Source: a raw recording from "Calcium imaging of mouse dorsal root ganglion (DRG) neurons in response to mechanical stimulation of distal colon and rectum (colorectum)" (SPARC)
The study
The authors removed mouse colorectum with spinal nerves and T12 to S1 ganglia still connected, kept them in Krebs solution at 32–34°C, and recorded ganglion neurons while stimulating the colorectum mechanically (distension, mucosal shear) and chemically (acidic hypertonic solution, inflammatory soup). The collection was made to characterize the chemosensitivity of colorectal afferents and locate them among the ganglia.

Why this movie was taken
It is one recording of many, of the S1 ganglion of mouse 20200930 (saline group; sex not given). By its file name, the stimulus is graded colorectal distension, steps from 15 to 60 mmHg; onset times are not recorded. VGLUT2 sensory neurons express GCaMP6f (brighter when calcium rises); only a small share of a ganglion's neurons serve the colon. Left: widefield fluorescence, reduced in size. Right: same field, aligned, each spot's rise over baseline relative to its surroundings (white 9%), lightly smoothed; it hides field-wide changes, and movement, focus shifts or debris can light it up. One frame in 7 of 1225 was kept (175), so brief events can be missed. No time stamps (complete recordings of the series last about 30–35 s) or scale.

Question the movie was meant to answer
Do any neurons in this ganglion change calcium during colorectal distension, and if so which, where and when?

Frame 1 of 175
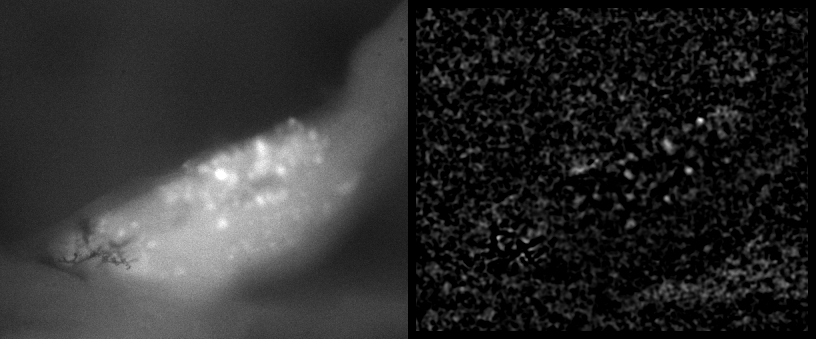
The S1 ganglion holds the cell bodies of sensory neurons, whose axons split to run outward to pelvic targets and inward to the spinal cord. Its GCaMP6f-expressing VGLUT2 neurons appear as bright round somata crowded along one flank, with dimmer, probably deeper ones in the haze beyond; the tissue tapers into a nerve or root at one end. Dark branches at the other end are probably pigment cells in the capsule, common in dark-furred mice.

When the colorectum stretches, mechanically gated channels in afferent endings depolarize them. If spikes reach the soma, voltage-gated calcium channels open and GCaMP6f brightens. Graded distension should therefore pick out the few colonic afferents here: low-threshold cells at small steps, high-threshold, probably nociceptive ones only at higher pressure.

For now the ganglion looks mostly quiet. Bright somata in the raw view need not be active, since resting brightness also reflects sensor expression and depth. Several soma-sized spots in the neuron-rich region do stand slightly above baseline, the clearest near the flank's edge. They could be ongoing firing, calcium still decaying from earlier activity, or early bleaching or focus drift. One frame cannot separate these, nor tie any spot to distension.

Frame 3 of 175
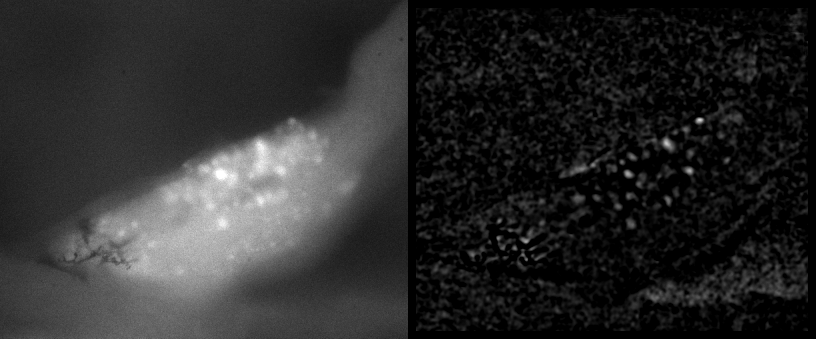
No neuron shows a distinct calcium response over this interval, probably about 0.4 s if the recording has the usual length. The somata that stood slightly above baseline at the start still do, in the same places and at about the same level. A dozen or more neighbours in the neuron-rich flank now show as well, but mostly because the background grain has fallen, so this is not recruitment of new cells.

So many neurons raised together, and holding steady, do not look like distension picking out a few colonic afferents. The ganglion's edge forms a streak, and the pigment cell branches are outlined too. Neither reports neuronal calcium, so a small shift in tissue position or focus is probably contributing, perhaps along with early bleaching of the sensor. Shared tonic activity or slowly decaying calcium remains possible. A true afferent response should instead rise in one soma independently of its neighbours and of the ganglion's edge, then decay.

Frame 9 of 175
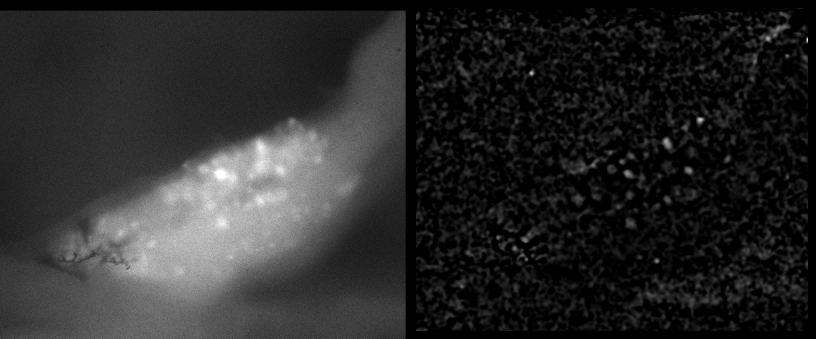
The ganglion is physically shifting, and no neuron shows a separate calcium response. Over roughly a second, the same somata in the neuron-rich flank stay raised and most fade slightly together. The widening blank margin left by alignment shows the tissue moving in the last few frames. A step of distension could tug the ganglion through its attached nerves, but bath flow or handling could do the same, so this does not date the stimulus.

As the tissue moves, the signals along the ganglion's edge and around the pigment cells weaken too, as does the haze beyond the far flank. That fits a positional or focus contribution to the early pattern, though bleaching or slow calcium decay could also dim the somata. A tiny new spot near the far flank is smaller than a soma and appears with one outside the tissue, so both are probably specks in the optics that stay put while the ganglion moves, not afferents firing.

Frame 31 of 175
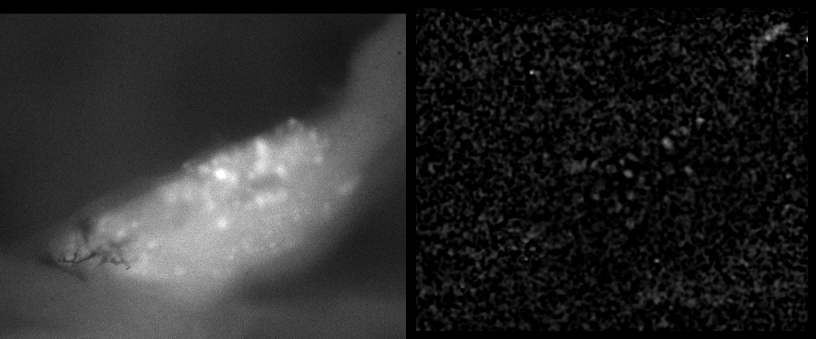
The ganglion is held away from its starting position, by roughly one soma diameter, and no neuron gives a distinct calcium response over these four seconds or so. The somata that began above baseline mostly continue to sink, including the one at the flank's edge, and only a few in the middle of the neuron-rich region persist faintly. The alignment margin also widens slightly during the hold, while tissue between the cells hardly dims. A slow, shared loss of soma contrast without fresh peaks therefore fits the held tissue creeping out of focus better than a volley from colonic afferents; some bleaching or settling calcium may add to it.

The clearest gain is a streak along the border of the nerve or root, which strengthens early and then persists. Axons there may carry GCaMP6f, but a signal confined to the tissue border while the ganglion stays displaced is more likely the nerve shifting or tilting than conducted spikes. The tiny spots near the far flank and outside the tissue hold steady without decaying, supporting the speck reading. A sustained hold like this could be a first distension step loading the nerves; if so, it has recruited no visible S1 neuron.

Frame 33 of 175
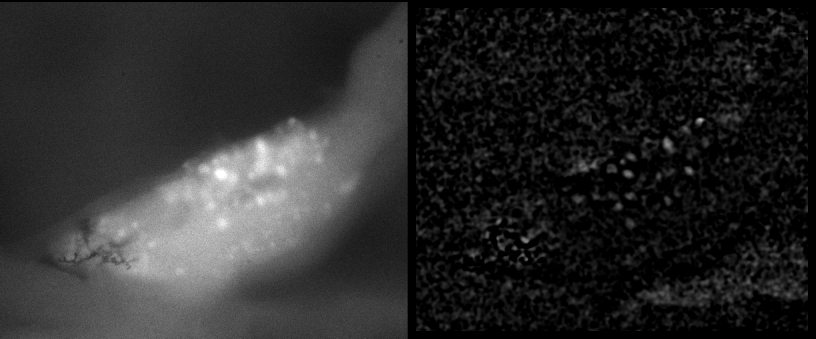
The ganglion is swinging back toward its starting position, and the neurons' shared brightening goes with that movement rather than with a distinct afferent response. In about 0.4 s the blank alignment margin nearly closes and the pigment cell branches look sharper, so focus has probably changed too. The same somata in the neuron-rich flank, including the one at its edge, strengthen together over both steps. The pigment cells' outlines and the haze beyond the far flank return with them, while the streak along the nerve border fades. The specks near the far flank and outside the tissue vanish, as fixed marks should once the ganglion is back in place.

Bleaching or settling calcium would not undo itself this way, so focus explains most of the earlier decline. A small calcium rise could still be hidden in these somata. Distension might have been released, taking tension off the attached nerves, but bath flow or handling would look the same.

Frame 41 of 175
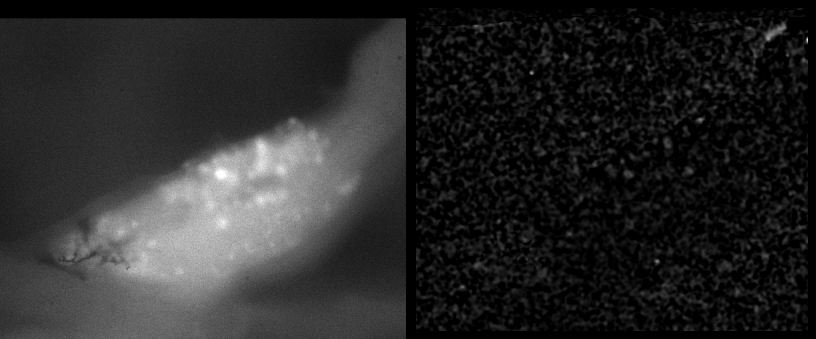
The ganglion rests near its starting position for a little over a second, then is pulled away again, and still no neuron gives an independent calcium response. While it is back, the same somata in the neuron-rich flank stay raised, and the ganglion's edge and pigment cell outlines sharpen with them. Then, within about half a second, the alignment margin reopens and the somata, edge, pigment outlines and haze beyond the far flank all fade together. The nerve-border streak and the small specks return.

Calcium clearance in neurons would not dim pigment cells and haze on the same schedule, so this second switch strengthens the movement and focus reading. The somata probably look raised mainly because this position differs in focus from the baseline, though a modest calcium change could still be masked.

The second pull already carries the ganglion about 40 to 50% further than the first, so it is not simply switching between two positions. A larger distension step loading the nerves harder could do this, but so could handling, and no recruited afferent yet ties it to distension.

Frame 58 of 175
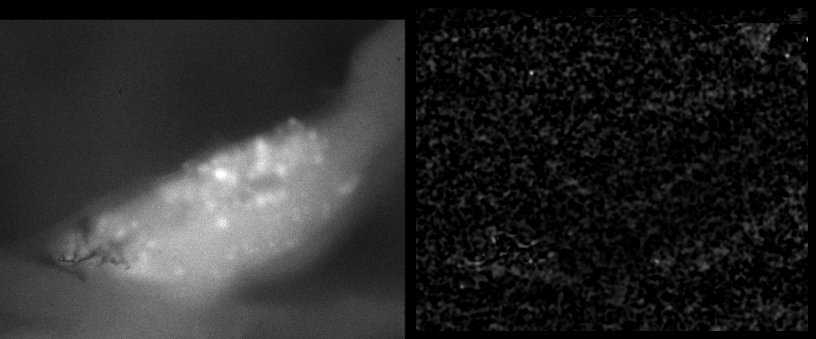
The ganglion is held in its second displaced position for roughly three seconds, and its neurons stay without a distinct calcium response. The faint remnants of raised somata in the neuron-rich flank sink into the flicker soon after the displacement, and none rises afresh. GCaMP6f somatic transients usually outlast the gap between kept frames, so sizeable firing in a focused colonic afferent should probably have shown; weak, deep or out-of-focus responses could still be missed.

The change is at the ganglion's two ends. The pigment cell branches become outlined again, with a faint band along the nearby border, while the nerve streak broadens into a dim wedge. The alignment margin barely widens, and soma contrast slips only slightly. With its middle nearly quiet, the ganglion is probably creeping a little and tilting under steady tension from its attached nerves, in a way alignment cannot correct.

The pigment outlines now return without the somata, so they mark distortion of the tissue and not one particular position.

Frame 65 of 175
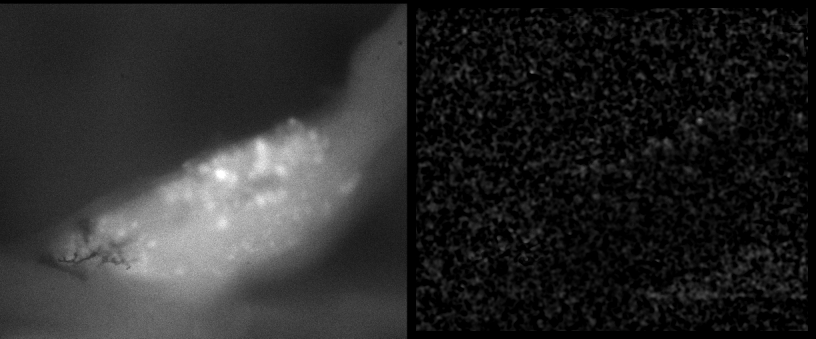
The ganglion swings back toward its starting position, and its neurons again show a weak shared change rather than a distinct afferent response. For just over a second it stays displaced and the somata stay quiet. Then, mostly within the last kept step, the alignment margin nearly closes, the nerve wedge and small specks fade out, and somata along the neuron-rich flank rise faintly together, the one at its edge most clearly. The haze beyond the far flank rises too. Calcium entering a few colonic afferents would not explain that wider pattern, so a focus change remains likelier.

The somata are still weak and the pigment outlines are fading, so the ganglion is probably caught mid-return and still settling.

Both displacements lasted about five seconds, and the second was the larger. Successive distension steps tugging on the nerves could explain that, but so could handling or another mechanical drive, and two cycles cannot establish a pattern.

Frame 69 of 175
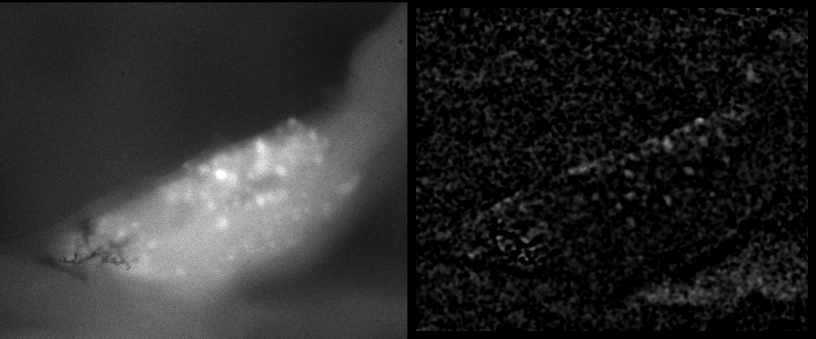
The ganglion finishes settling back near its starting position, and its neurons brighten as a group, with no colonic afferent standing apart. Over roughly 0.8 s, somata along the neuron-rich flank strengthen, mostly within the first two kept steps, and then hold. Several somata deeper in the ganglion emerge with them as separate spots, in step with the pigment cell outlines and the haze beyond the far flank.

The near flank's edge becomes an almost continuous streak, while a band along the far flank shows no rise at all. Firing neurons would not produce that lopsided border, but a small residual shift, tilt or refocusing of the ganglion would. Sharper focus probably also explains the deeper somata, though a calcium rise hidden among them cannot be excluded.

The somata regain most, but not all, of the contrast they had in the previous rest, so the tissue has probably not sprung back completely; slight bleaching may add to this. The movement may still be distension pulling on the nerves, but recruitment remains undemonstrated.

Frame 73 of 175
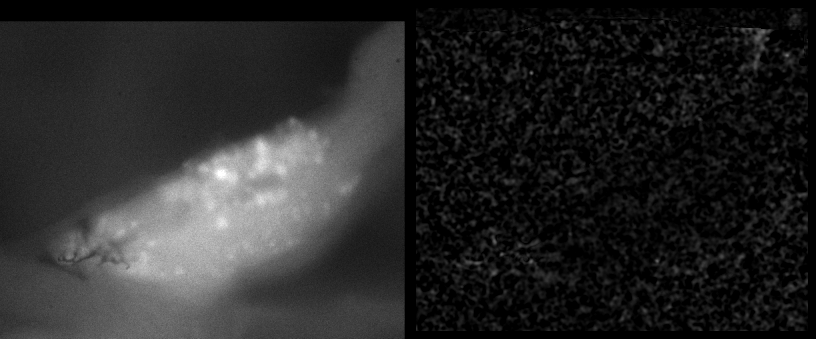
The ganglion is pulled away from its resting position a third time, and its neurons lose their shared brightening with no colonic afferent left standing out. The somata hold until the pull begins, then sink into the flicker within about one kept step as the alignment margin reopens. Deeper somata, the near-flank streak and the haze beyond the far flank go with them, while the nerve-border signal and small specks return. Calcium extrusion would not clear all of these together, so the deeper somata were probably revealed by focus rather than by firing.

The pulls now look both regular and graded. Each starts about 32 kept frames after the last, roughly six and a half seconds, with about five displaced, and each carries the ganglion further than the one before. In this kind of preparation the colorectum is distended in computer-controlled 5 s steps of rising pressure [PMC6513768], so distension tugging through the nerves fits better than an even rhythm from a pump, though no pressure trace confirms it. If distension is the cause, it has not yet evoked a clear S1 response.

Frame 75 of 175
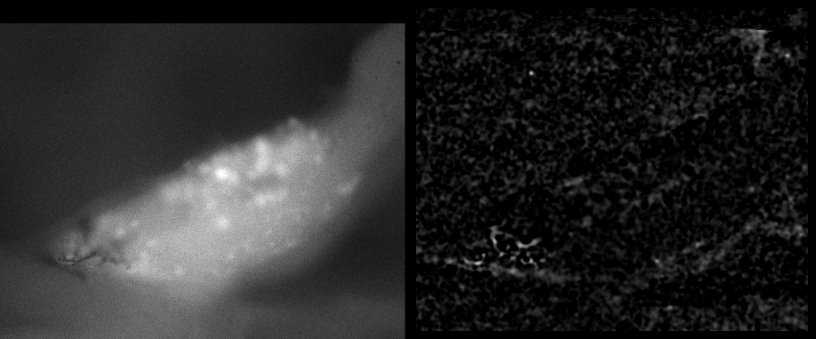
The ganglion is flexing or tilting further in this third pull, and no neuron gives a calcium response that stands apart from the movement. Mostly within one kept step, about 0.2 s, the alignment margin widens slightly, the pigment cell branches become sharply outlined and a diffuse band rises along the far flank. All then hold or strengthen slightly. The near-flank somata that brightened together at rest do not return.

That is roughly the reverse of the resting pattern, in which the near flank was raised and the far flank was not, so the ganglion has probably shifted or tilted across its width. A faint elongated patch in the neuron-rich region and a few small spots by the far flank rise in the same step; weak firing there cannot be excluded, but their shared timing favours displacement.

Pigment outlines also returned during the second pull, but later, so the pulls may recur regularly without deforming the ganglion identically.

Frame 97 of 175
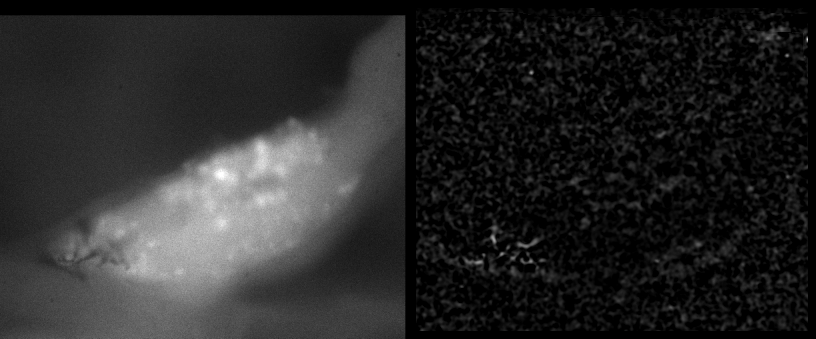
The ganglion stays in its third pulled position for about four seconds and starts back within the last kept step, and no neuron adds a distinct calcium response. During the hold, the pigment outlines, far-flank band and nerve wedge persist. As the alignment margin narrows they weaken together, though the near-flank somata have not yet brightened as a group.

The elongated patch in the neuron-rich region keeps its place during the hold, without a peak or decay of its own, then fades with the return. By late in the hold, faint ridges surround darker, soma-sized gaps nearby. Defocused somata spilling light into the spaces between them would look like this, so the patch is probably not a firing afferent.

This return comes about 24 kept frames, close to five seconds, after the pull began, as in the first two. Equal holds with a displacement that grows each time are what timed steps of rising distension should produce, and a pump running at constant strength should not, although the source remains an inference.

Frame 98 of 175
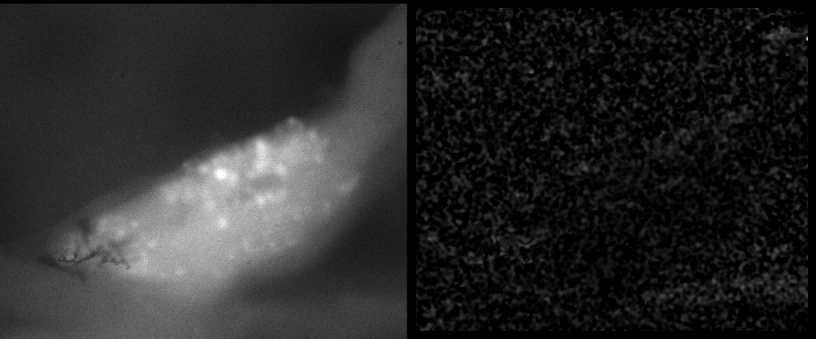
The ganglion is most of the way back to its starting position after the third pull, and no neuron gives a distinct calcium response on the way. Within this one kept step, about 0.2 s, the alignment margin nearly closes. The far-flank band and the small spots beside it sink into the flicker, and the pigment outlines almost vanish. Calcium extrusion from neurons would not erase pigment outlines too.

The raw view shows the optical cause more directly: the pigment cell branches, smeared one step ago, are now crisp and dark. The pigment signal during the pull was therefore probably light blurred across dark branches by defocus or motion.

Haze beyond the far flank rises faintly, as in the previous returns, but the near-flank somata show at most a diffuse lift. They lagged the margin's closing last time as well, so they may yet strengthen together as the tissue settles. A small afferent response during this fast movement could be missed.

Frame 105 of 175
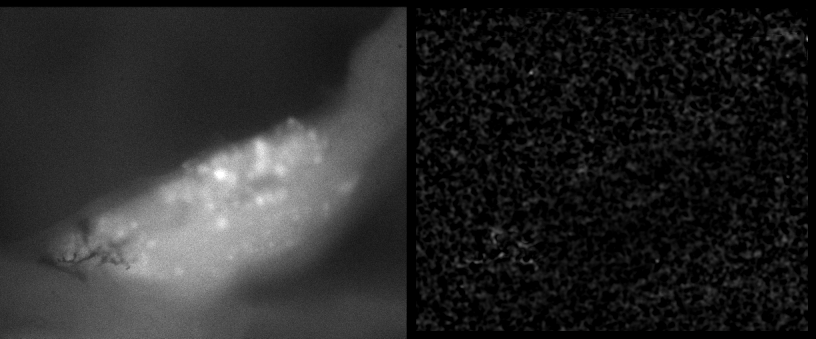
The ganglion settles at its resting position for just over a second and is then pulled away a fourth time, and again no colonic afferent responds apart from the rest. As the last note anticipated, somata along the near flank brighten together within one or two kept steps, and a few deeper ones emerge faintly by late in the rest. The haze beyond the far flank strengthens alongside them.

All of this sinks into the flicker in the last kept step, as the alignment margin reopens, pigment outlines sharpen and a small speck returns near the far flank. Neurons clearing calcium independently would not fade in step with haze outside the ganglion, so refocusing remains the better reading, though a small response could be masked.

This pull starts about 32 kept frames after the third, matching the earlier spacing. Even spacing is what an automated distension protocol would give, and the growing displacement of the first three pulls fits rising pressure better than a constant pump; rhythmic colonic contraction remains possible but need not be so evenly timed.

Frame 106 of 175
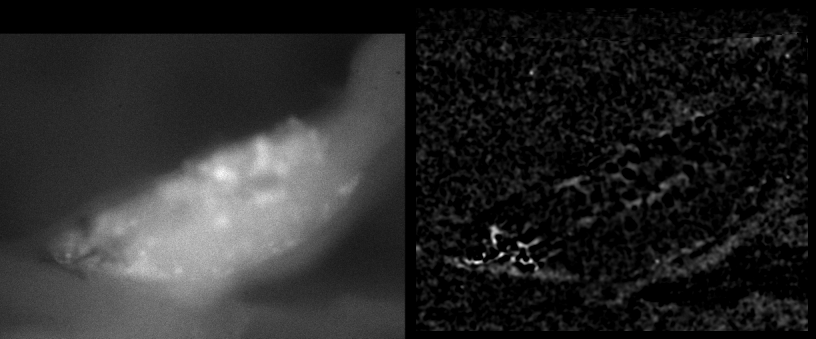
The ganglion makes most of its fourth displacement within this one kept step, about 0.2 s, and no neuron shows a calcium response separable from it. The alignment margin, barely open one step ago, widens sharply. The somata blur into one another in the raw view and the pigment cell branches lose their crisp dark lines, so the tissue has left focus or is moving during the exposure.

That accounts for the rest. Faint ridges appear between dark, soma-sized gaps in the neuron-rich region, as expected when defocused cell bodies spill light into the spaces around them. Firing neurons should instead brighten at their centres. The bright pigment outlines and the diffuse far-flank band rise in the same step, repeating the third pull's pattern.

A few small spots along the far flank also lift, but they share this onset, so weak firing there is possible yet unsupported. The recurrence favours a repeatable mechanical tilt over afferent recruitment, without identifying its source.

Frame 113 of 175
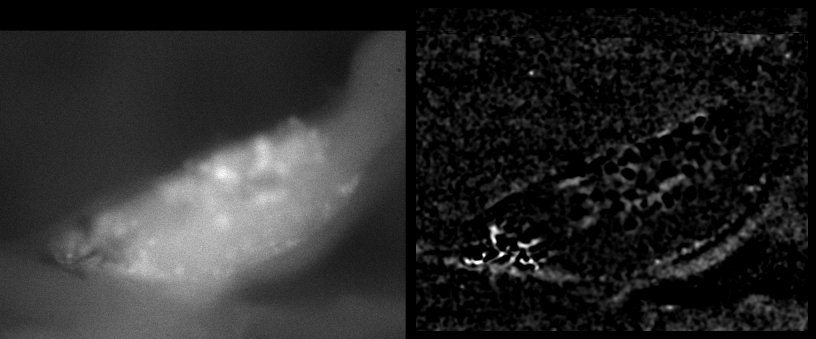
The ganglion recoils slightly from the fourth displacement and then holds there for just over a second, with no neuron giving a distinct calcium response. The alignment margin narrows a little within the first kept step and then stays nearly fixed. Attached tissue overshooting and relaxing elastically would do this, but the driving force could also have eased.

Soma-sized dark gaps stand out across the neuron-rich region, with ridges between them. They seem to sharpen early, but the somata themselves stay equally blurred throughout, so this is mostly the time-averaging of the signal catching up. Many neurons losing calcium at once is unlikely: where a cell can be measured alone, its centre dims while its light spreads wider, with no loss overall. The gaps are clearer than in the third pull because the neurons are further out of focus.

Along the far flank, a row of small spots and the band beside it stay raised together. With no separate peaks or decays, they fit that flank tilting toward the focal plane better than afferent firing, although weak sustained activity could be hidden there.

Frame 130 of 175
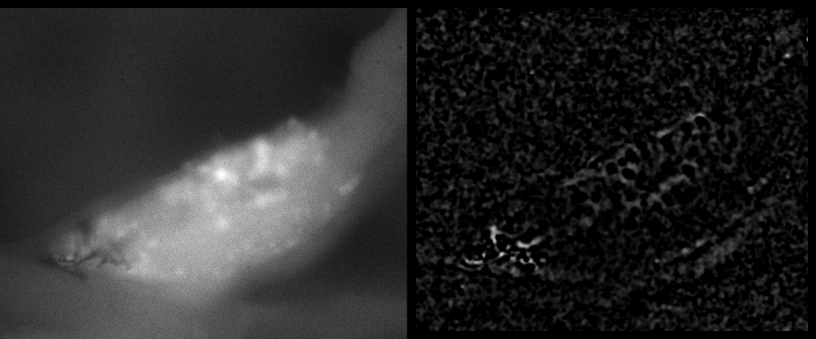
The ganglion holds its fourth displaced position for roughly three seconds and then, within the last kept step, swings most of the way back, with no neuron giving a distinct calcium response. During the hold, the pigment outlines, far-flank band and soma-sized dark gaps keep their places and strength, apart from flicker. The small spots along the far flank also stay nearly level, showing neither a peak nor a decay of their own.

As the alignment margin nearly closes, the spots fade along with the band beside them. I had left open weak sustained firing in those spots; this shared timing makes it less likely, because calcium clearance in neurons would not follow the tissue's position.

The pigment branches are sharper in the raw view but still softer than at rest, and their outlines and the dark gaps persist faintly, so focus has only partly returned. The hold again lasts about 24 kept frames, close to five seconds, and it is the largest of the four displacements. Equal holds of growing size fit four automated distension steps better than a constant mechanical rhythm.

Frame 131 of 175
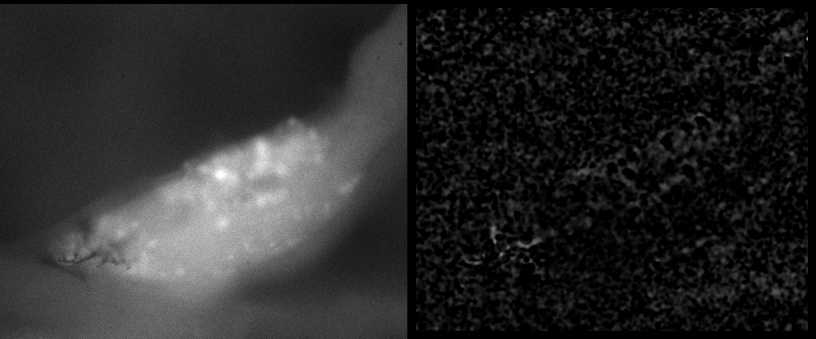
The ganglion completes more of its fourth return, and no neuron gives a calcium response separable from it. Within this one kept step, about 0.2 s, the alignment margin narrows further and somata across the neuron-rich flank sharpen in the raw view. The soma-sized dark gaps and the ridges between them weaken together, as refocusing cell bodies should, and the pigment outlines fade with them.

The small far-flank spots and the band beside them sink almost into the flicker. Several of these spots are real small somata that do the opposite of the near flank: they are crisper while the ganglion is displaced and soften as it returns. In one clear cell the image was narrower and brighter during the pull, with about the same total light, so tilt into focus probably produced the spot rather than afferent firing. Small local misalignment may add to it.

Haze beyond the far flank rises faintly, as in earlier returns. The near-flank somata have not yet brightened as a group, so the tissue is probably still settling, and a weak distension response could be masked.

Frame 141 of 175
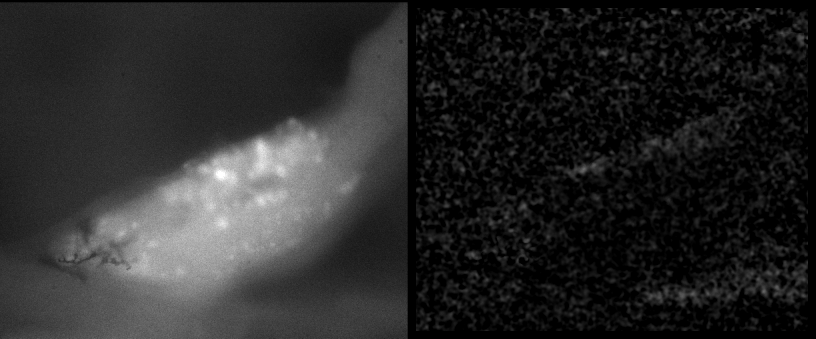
The ganglion settles back at rest for almost two seconds, and no neuron shows a distinct calcium response. Pigment outlines and soma-sized dark gaps disappear within about half a second. A faint band builds along the near flank with haze beyond the far flank, and both then hold. The somata do not re-emerge as crisp spots, so focus or tilt probably differs slightly from earlier rests. Cells back in focus might still show calcium lingering from strong firing during the pull, but none stands out, though weak or quickly cleared signals could be missed.

A fifth pull was due about four kept frames ago and has not come. Four holds of about five seconds, each displacing the ganglion further than the last, match the published routine of 5 s steps at 15, 30, 45 and 60 mmHg [PMC6513768], so the steps were probably tugging the ganglion through its nerves. Without a pressure trace this stays an inference; if correct, even the highest step recruited no clear S1 afferent.

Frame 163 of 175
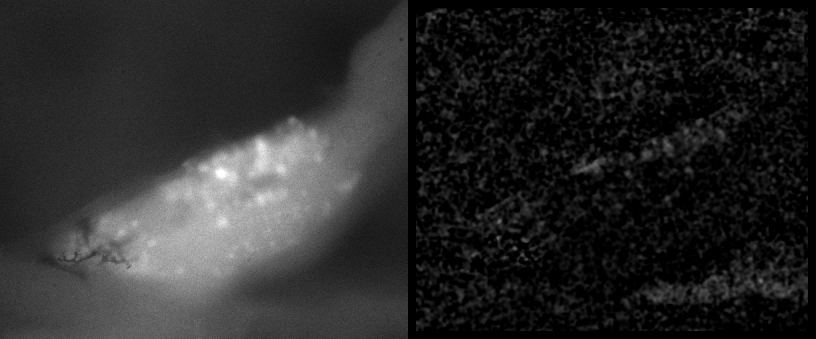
The ganglion stays at rest for about four more seconds, and no neuron shows a distinct calcium response. The near-flank band strengthens slowly and a few somata within it become separable again by the end. Faint pigment cell outlines return early in the interval, and the haze beyond the far flank rises slightly. Neurons, pigment cells and haze creeping up together, without a peak or decay, fit tissue and focus drifting back toward the earlier resting state, probably as the stretched nerves and capsule relax viscoelastically. A slow, small calcium rise in the near-flank somata remains possible, but none leads its neighbours.

The fifth pull is now about five seconds overdue, which further favours four discrete stimuli, plausibly the distension steps, over any continuing rhythm. With the ganglion still, delayed or lingering firing in a focused colonic afferent should be easier to see than during the pulls, yet none appears.

